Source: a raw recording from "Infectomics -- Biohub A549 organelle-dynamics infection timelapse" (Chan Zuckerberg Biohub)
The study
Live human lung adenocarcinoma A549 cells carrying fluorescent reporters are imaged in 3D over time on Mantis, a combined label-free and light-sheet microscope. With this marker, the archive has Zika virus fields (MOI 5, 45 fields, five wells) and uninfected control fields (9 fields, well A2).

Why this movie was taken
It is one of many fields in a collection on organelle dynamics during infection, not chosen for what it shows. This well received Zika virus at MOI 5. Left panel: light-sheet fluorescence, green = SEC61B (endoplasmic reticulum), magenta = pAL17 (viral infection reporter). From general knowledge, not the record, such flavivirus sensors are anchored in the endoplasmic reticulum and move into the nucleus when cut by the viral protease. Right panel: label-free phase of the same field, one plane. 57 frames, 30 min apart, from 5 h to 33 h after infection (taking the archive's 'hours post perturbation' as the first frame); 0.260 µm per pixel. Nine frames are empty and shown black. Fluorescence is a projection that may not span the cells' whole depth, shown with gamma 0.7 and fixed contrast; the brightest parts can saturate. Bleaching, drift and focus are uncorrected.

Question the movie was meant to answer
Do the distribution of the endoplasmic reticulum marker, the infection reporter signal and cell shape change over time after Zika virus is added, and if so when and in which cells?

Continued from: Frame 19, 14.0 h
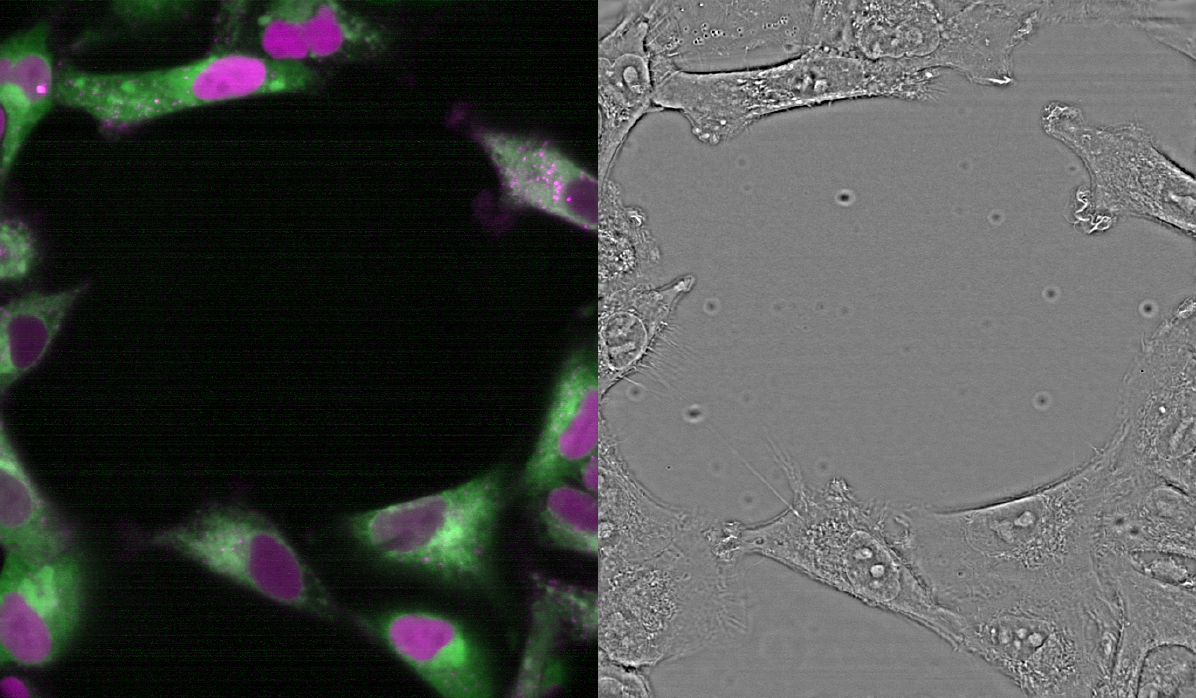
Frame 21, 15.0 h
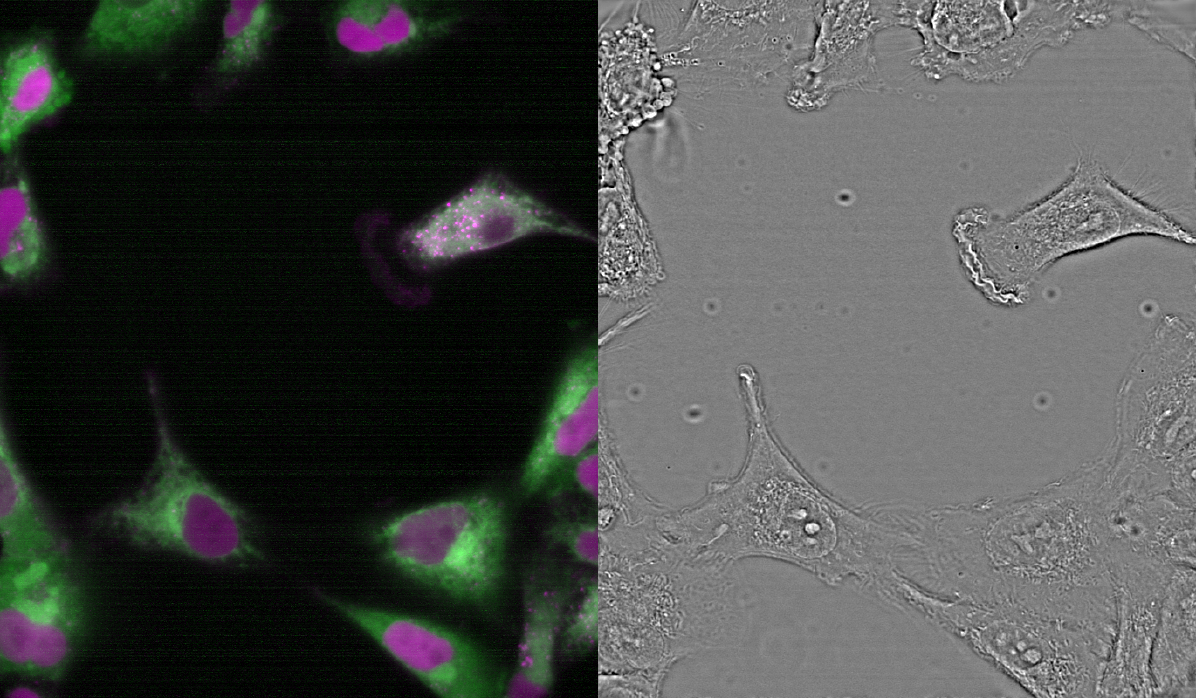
The upper-edge cell, whose nucleus is strongly sensor-positive, has probably contracted violently. It shortened and slid toward the left margin by 14.5 h; at 15 h a compact, heavily blebbed cell with a small sensor-bright nucleus sits where it was heading. Strong actomyosin contraction would explain this, and earlier blebbing cells recovered, but early death is possible. Its nuclear excess over cytoplasm persists, so cleavage rather than compaction explains the contrast. A previously marginal cell ruffled into the vacated gap.

The cell opposite resolved its competing fronts: one ruffle was lost by 14.5 h, and the survivor widened into a crescent as the rear narrowed into a tail. Its ruffle contains faint sensor without visible SEC61B, while its nucleus stays dimmer than the puncta-rich cytoplasm, so no cleavage is evident there.

The lower-group cell repolarised, growing a slender process within half an hour that then stalled; its nuclear sensor drew level with its cytoplasm, mostly because the cytoplasm dimmed. In the cell below it, juxtanuclear ER spread out as the body lengthened, whereas the indented-nucleus neighbour's ER condensed beside its nucleus just as that nucleus, at half until 12 h, also drew level. ER condensation and sensor shift now coincide in that cell.

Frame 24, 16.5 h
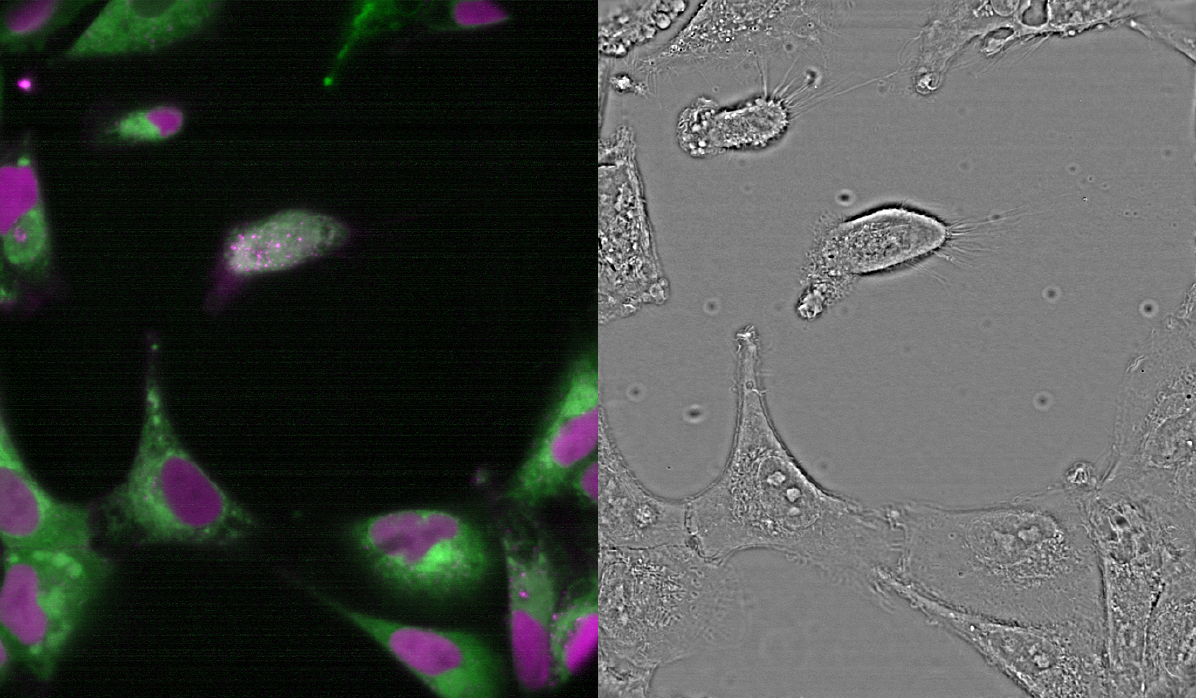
The puncta-rich cell repeated its competition between fronts. Its broad ruffle narrowed by 15.5 h and split in two by 16 h; by 16.5 h one front remained, and the tail had retracted into an ovoid body trailing fibres. SEC61B-labelled ER now obscures its nucleus, which was still no brighter than its cytoplasm at 16 h.

The cell that had ruffled into the upper gap broke free, compacted and blebbed by 16 h. Its sensor-positive nucleus sits at the rear behind dense ER, another polarised contraction. The heavily blebbed upper-edge cell smoothed and spread from 15.5 h, making early death less likely. A dimmer nucleus now lies partly out of view there and may be the same cell.

The lower-group cell's process resumed slow extension as beaded ER moved into the shaft, perhaps along microtubules; its nucleus now exceeds its cytoplasm about 1.6-fold. Its neighbour's nucleus is deeply notched beside a persistent ER mass, and its nuclear sensor has overtaken the cytoplasm for the first time, about 1.2-fold at 16 to 16.5 h, with the nucleus itself brighter than at 12 h. The lower-left cell has broken its ER into several rounded patches and reached nearly threefold. Viral remodelling with protease activity is now probable in both.

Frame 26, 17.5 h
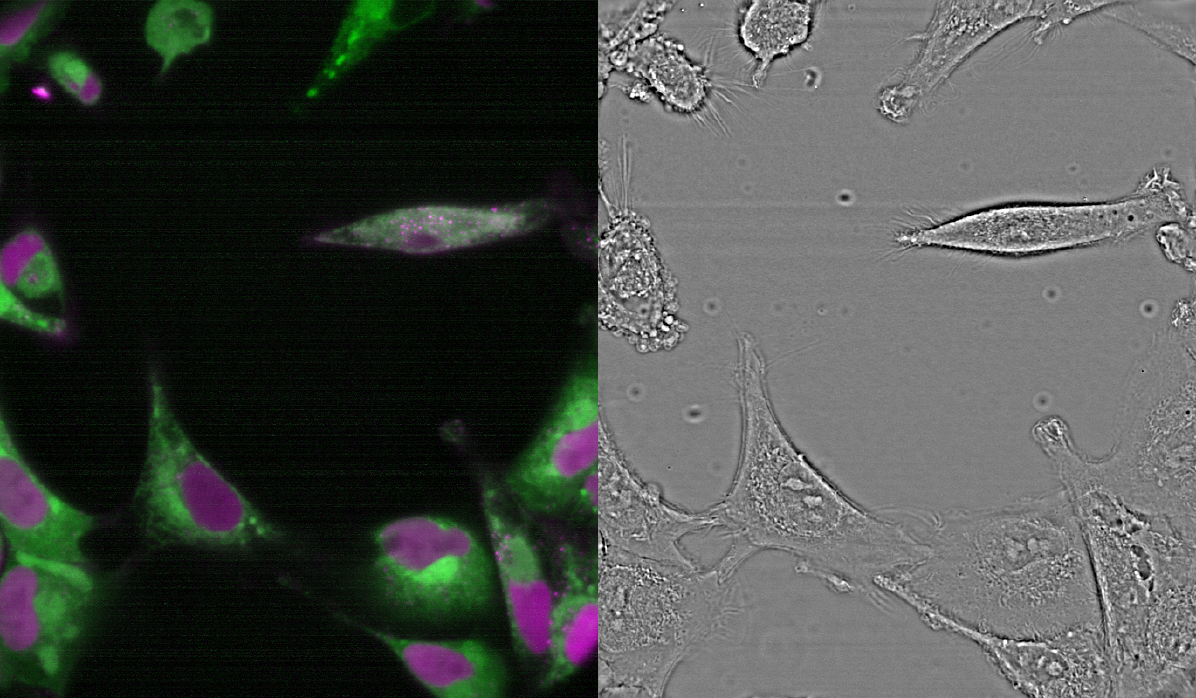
The puncta-rich cell reversed its polarity within half an hour: the front it had kept collapsed, and by 17 h a ruffle had grown from its former rear, leaving retraction fibres where it used to lead. By 17.5 h the cell was a spindle advancing the other way. Stretching exposed its nucleus again, which is still only modestly sensor-positive.

Contraction continues elsewhere. A spread upper-edge cell rounded by 17 h, then put out a blunt process; its nucleus is hard to make out, so mitotic entry remains possible. The left-margin cell shortened and blebbed, trailing fibres. Beside its sensor-bright nucleus, a rounded ER mass keeps a sensor spot at its centre, perhaps the Golgi-centrosome region or a remodelled compartment.

The notched nucleus became less deeply indented, yet its neighbouring SEC61B mass persisted and became more compact. Its nuclear sensor rose at the same time, to about 1.7 times the cytoplasmic level, as the cytoplasm lost signal. Simple nuclear squeezing explains neither change, so this cell now joins ER condensation to protease activity in sequence. In the lower-left pair, the upper cell has followed the lower one, its nucleus now nearly twofold over its cytoplasm.

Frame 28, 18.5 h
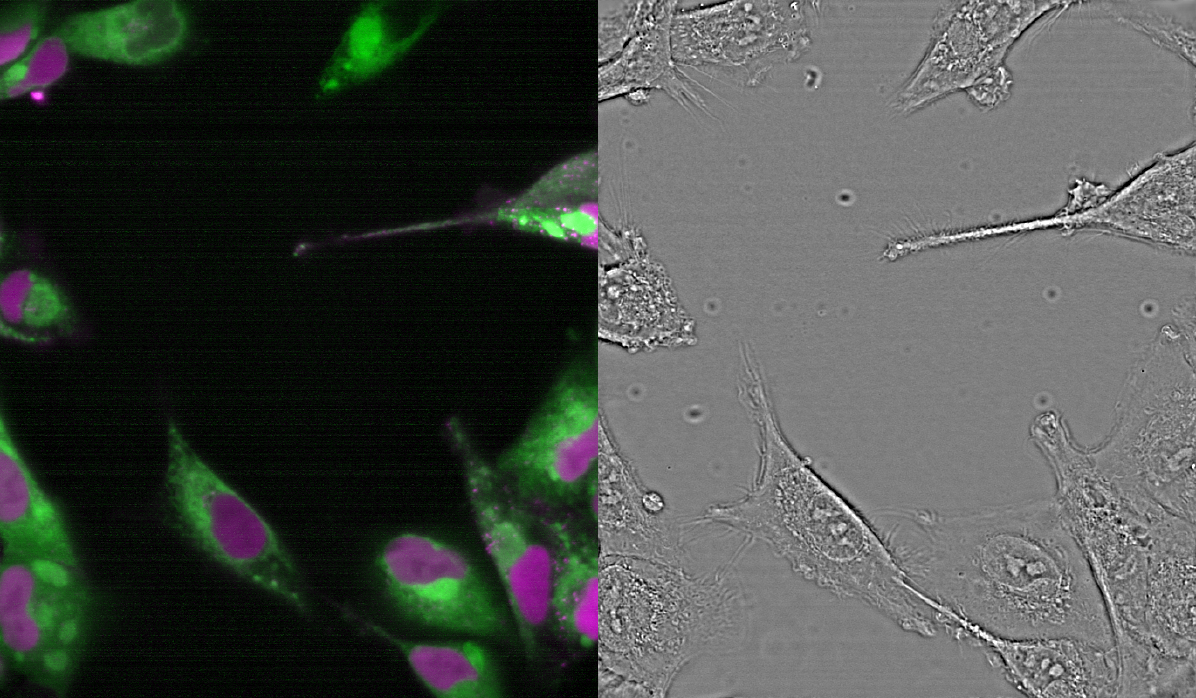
A cell with strikingly rearranged ER has entered beside the puncta-rich cell. Its SEC61B-labelled ER is packed into large, smooth globules among sensor puncta, beside a sensor-bright nucleus partly out of view. Because it arrived this way, neither the onset of clustering nor its nuclear rise can be timed; ER stress or SEC61B overexpression could also form such inclusions. A milder version could be followed from the start: the lower-left cell's single ER patch has become several rounded ones beside an indented nucleus that now holds over three times the cytoplasmic sensor. In other work Zika ER clusters likewise start at several sites (PMC10754076).

The puncta-rich cell kept its reversed polarity and moved toward the newcomer. Its former front stayed anchored and was drawn into a thin ER-containing tail; its nucleus was still modest at 18 h.

The rounded upper-edge cell flattened by 18 h with a single nucleus exposed, arguing against mitosis. That nucleus stays dimmer than its cytoplasm, so not every cell has responded. Its compact neighbour also spread again, another reversible contraction.

The notched nucleus remains dented by its SEC61B mass and has reached about twofold, so structural change and protease readout are coupled there.

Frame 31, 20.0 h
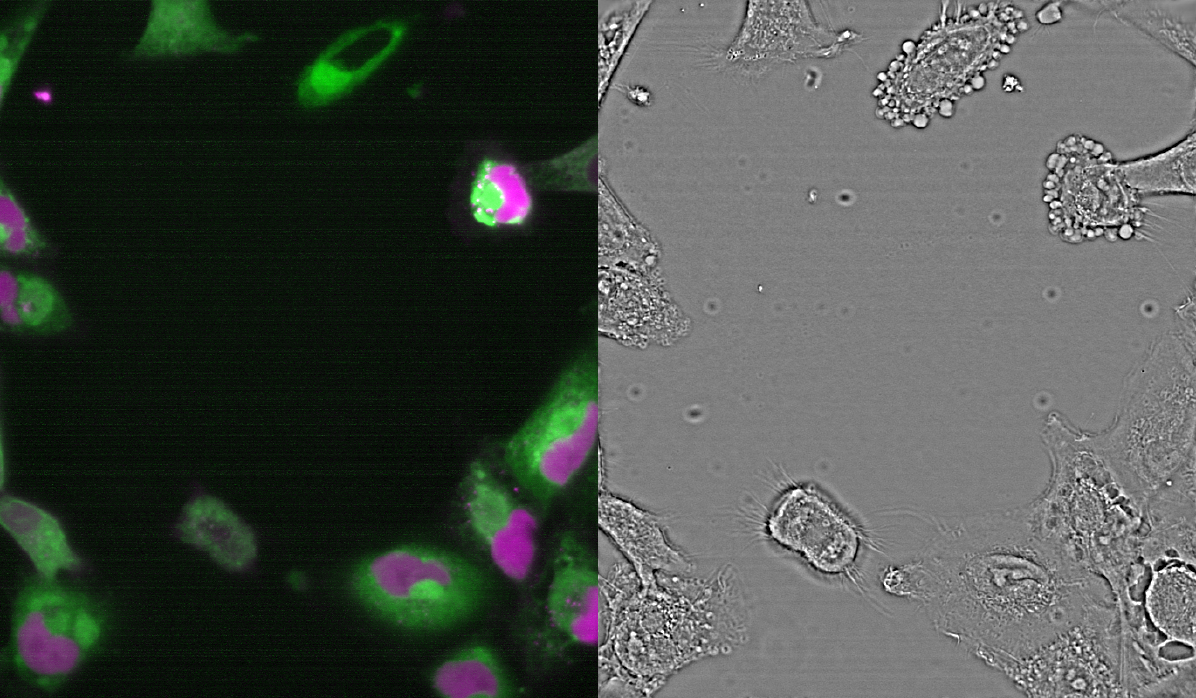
Two cells with sensor-positive nuclei have entered mitosis, so viral protease activity does not block it. The isolated spindle cell in the lower group drew in its processes by 19.5 h as its nuclear sensor signal disappeared, then became compact and refractile by 20 h, with retraction fibres around it and a slight waist suggesting the start of division. The upper cell of the lower-left pair lost its nuclear sensor at 19 h and was round and refractile at 19.5 h; by 20 h it had flattened with a faint nucleus, probably as one daughter. Both nuclei had held over twice the cytoplasmic sensor at 18.5 h. Nuclear-envelope breakdown disperses the soluble pool, so this loss is not a reversal of cleavage.

The ER-globule cell moved inward, exposing an intensely sensor-positive nucleus, then contracted and blebbed by 20 h while its SEC61B globules packed against that nucleus. Infection with protease activity is likely, though its onset was not seen. Its neighbour, whose anchored tail withdrew by 19 h, has a much dimmer nucleus.

An upper-edge cell has blebbed since 19 h, with debris nearby at 20 h; early death is possible. It contains no measurable sensor anywhere, so its dark nucleus says nothing about cleavage. The notched nucleus still wraps its ER mass and has passed threefold.

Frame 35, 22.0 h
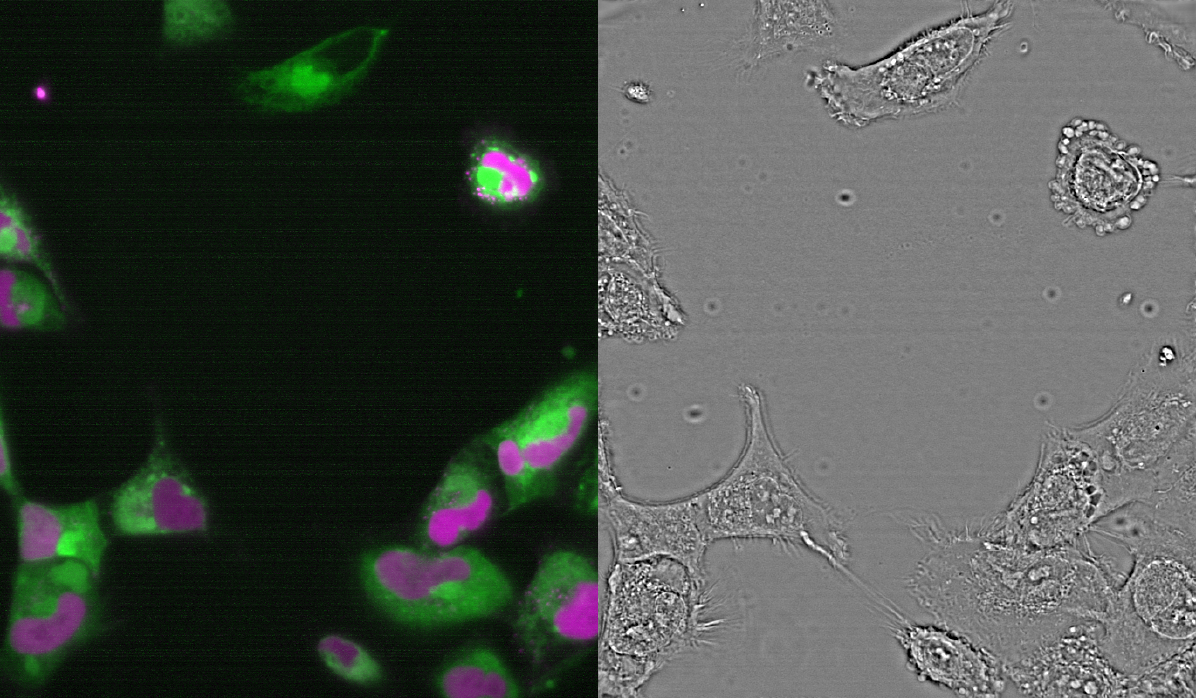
Both mitotic cells completed division, so cells whose nuclei were already sensor-positive can still finish mitosis about 20 h after virus addition. By 20.5 h the spindle's two daughters were moving apart and sensor was refilling their nuclei. One then spread, joined the lower-left cells and extended a process, while its sister stayed compact; the strand between them thinned, perhaps a late cytokinetic bridge or retraction fibre. The other division left one daughter in the lower-left group and probably a second at the margin, tethered by a thin process. The group's daughter recovered a strong nuclear sensor excess by 20.5 h and condensed its ER into a compact mass beside the nucleus by 21 h, within about 90 minutes of mitosis.

The upper-edge blebbing cell smoothed and extended a broad, SEC61B-filled front between 21.5 and 22 h, which makes early death unlikely. The ER-globule cell stayed blebbed as its neighbour withdrew. Its sensor-bright nucleus looks divided into lobes by dense ER, through compression or early injury, but fragmentation is unproven.

In the right cluster, a sensor-bright nucleus curls around ER containing puncta, and beside its neighbour's elongated nucleus a rounded sensor-positive body emerged, probably a nuclear lobe. The notched cell's ER mass is less distinct although its nuclear excess reached over fourfold.

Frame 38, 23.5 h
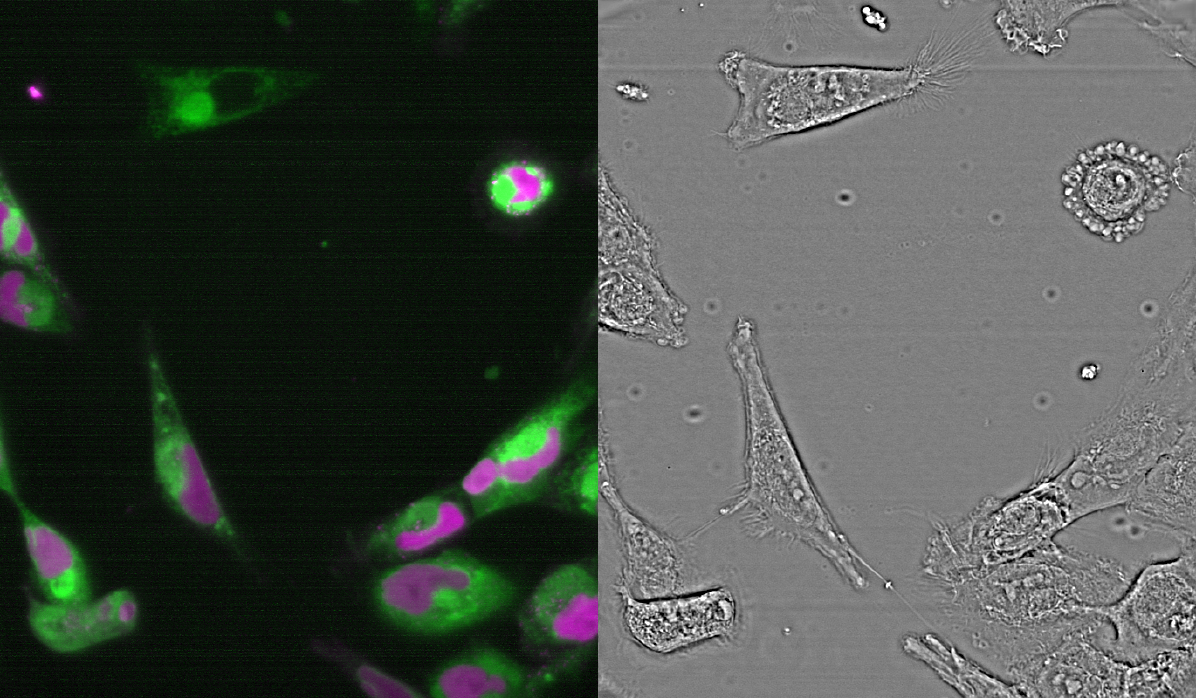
A cell in the lower-left group has probably entered apoptosis, the strongest evidence of death so far. At 22 h it was spread, with rounded SEC61B-labelled ER patches and a curved nucleus; it is the cell whose ER patches were flagged at 18.5 h. By 22.5 h it had contracted into large, grape-like blebs, and its nuclear sensor signal was reduced to small rounded bodies, consistent with nuclear fragmentation. By 23.5 h the blebs had merged into a sausage-shaped body, but no intact nucleus returned, unlike in earlier recoveries. Its nuclear sensor had overtaken its cytoplasm at about 10 h and reached over fourfold by 22 h, so death came some 12 h after the onset of protease activity. In other work more than half of A549 cells die within 16 h of that step (PMC5850402), so Zika is the likely cause.

The spread daughter released that group and became a spindle, its nucleus stretching alongside beaded ER. A thread carrying a small dot still points toward its sister, favouring a late cytokinetic bridge with a midbody.

The ER-globule cell remains blebbed and rounder. The upper-edge migrating cell gathered its ER into a compact ball beside a dark nucleus; it has no measurable sensor, so protease activity there is unreadable.

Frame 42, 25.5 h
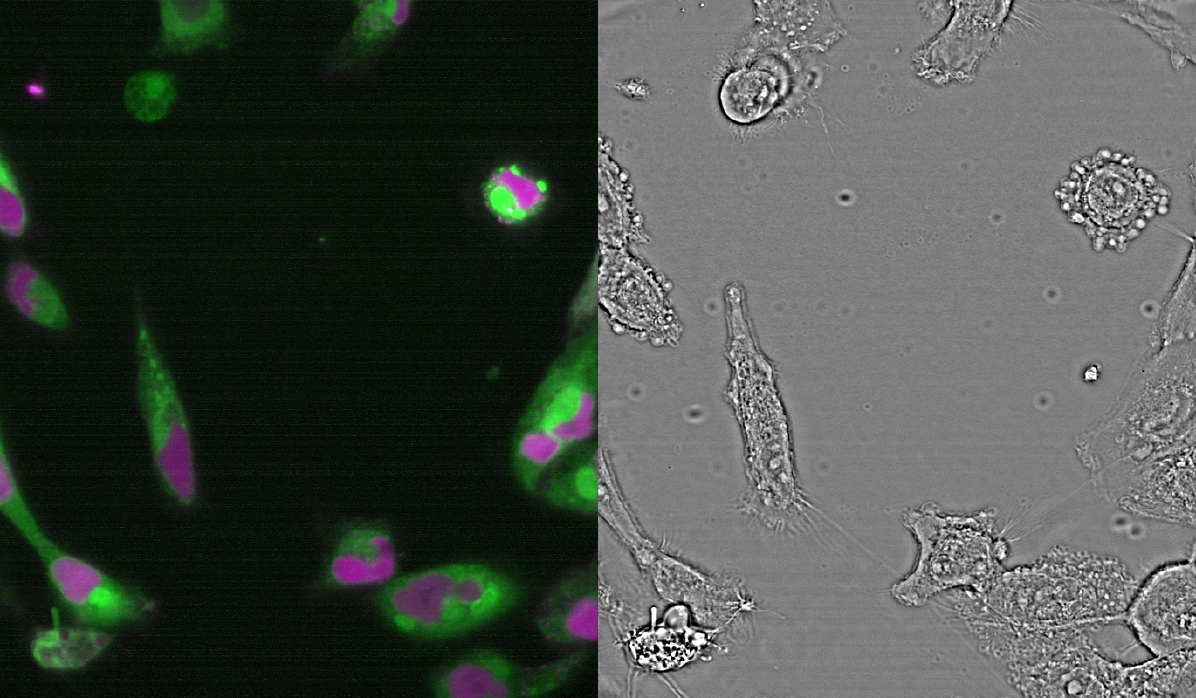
A second cell has probably died, and it was the one in which the sensor is least informative. The upper-edge migrating cell, its ER already balled beside a sensor-dark nucleus, contracted into large blebs by 24 h. By 25 h it was a smooth, refractile sphere with an adjoining bubble, its SEC61B dimmer and divided into rounded compartments, and its nuclear outline lost. This suggests ER vacuolation and a failing plasma membrane. ER clustering preceded death, but without sensor in this cell infection cannot be confirmed.

The lower-left apoptotic body collapsed from 24.5 h into granular, SEC61B-poor remains without nuclear bodies, strengthening that diagnosis. By contrast, the ER-globule cell briefly relaxed its blebs at 24.5 h and contracted again by 25 h; its broad sensor-bright nucleus makes fragmentation unlikely.

In the right cluster, two joined cells pulled apart on a stretched strand, then spread separately. The rounded sensor-positive body travelled with its neighbouring nucleus, consistent with a lobe. Most survivors with readable sensor now hold it mainly in the nucleus, over twofold even in the spindle daughter and over fourfold in the notched cell and the right cluster. Absolute nuclear levels have begun to fall in some of them, probably through bleaching or lost expression.

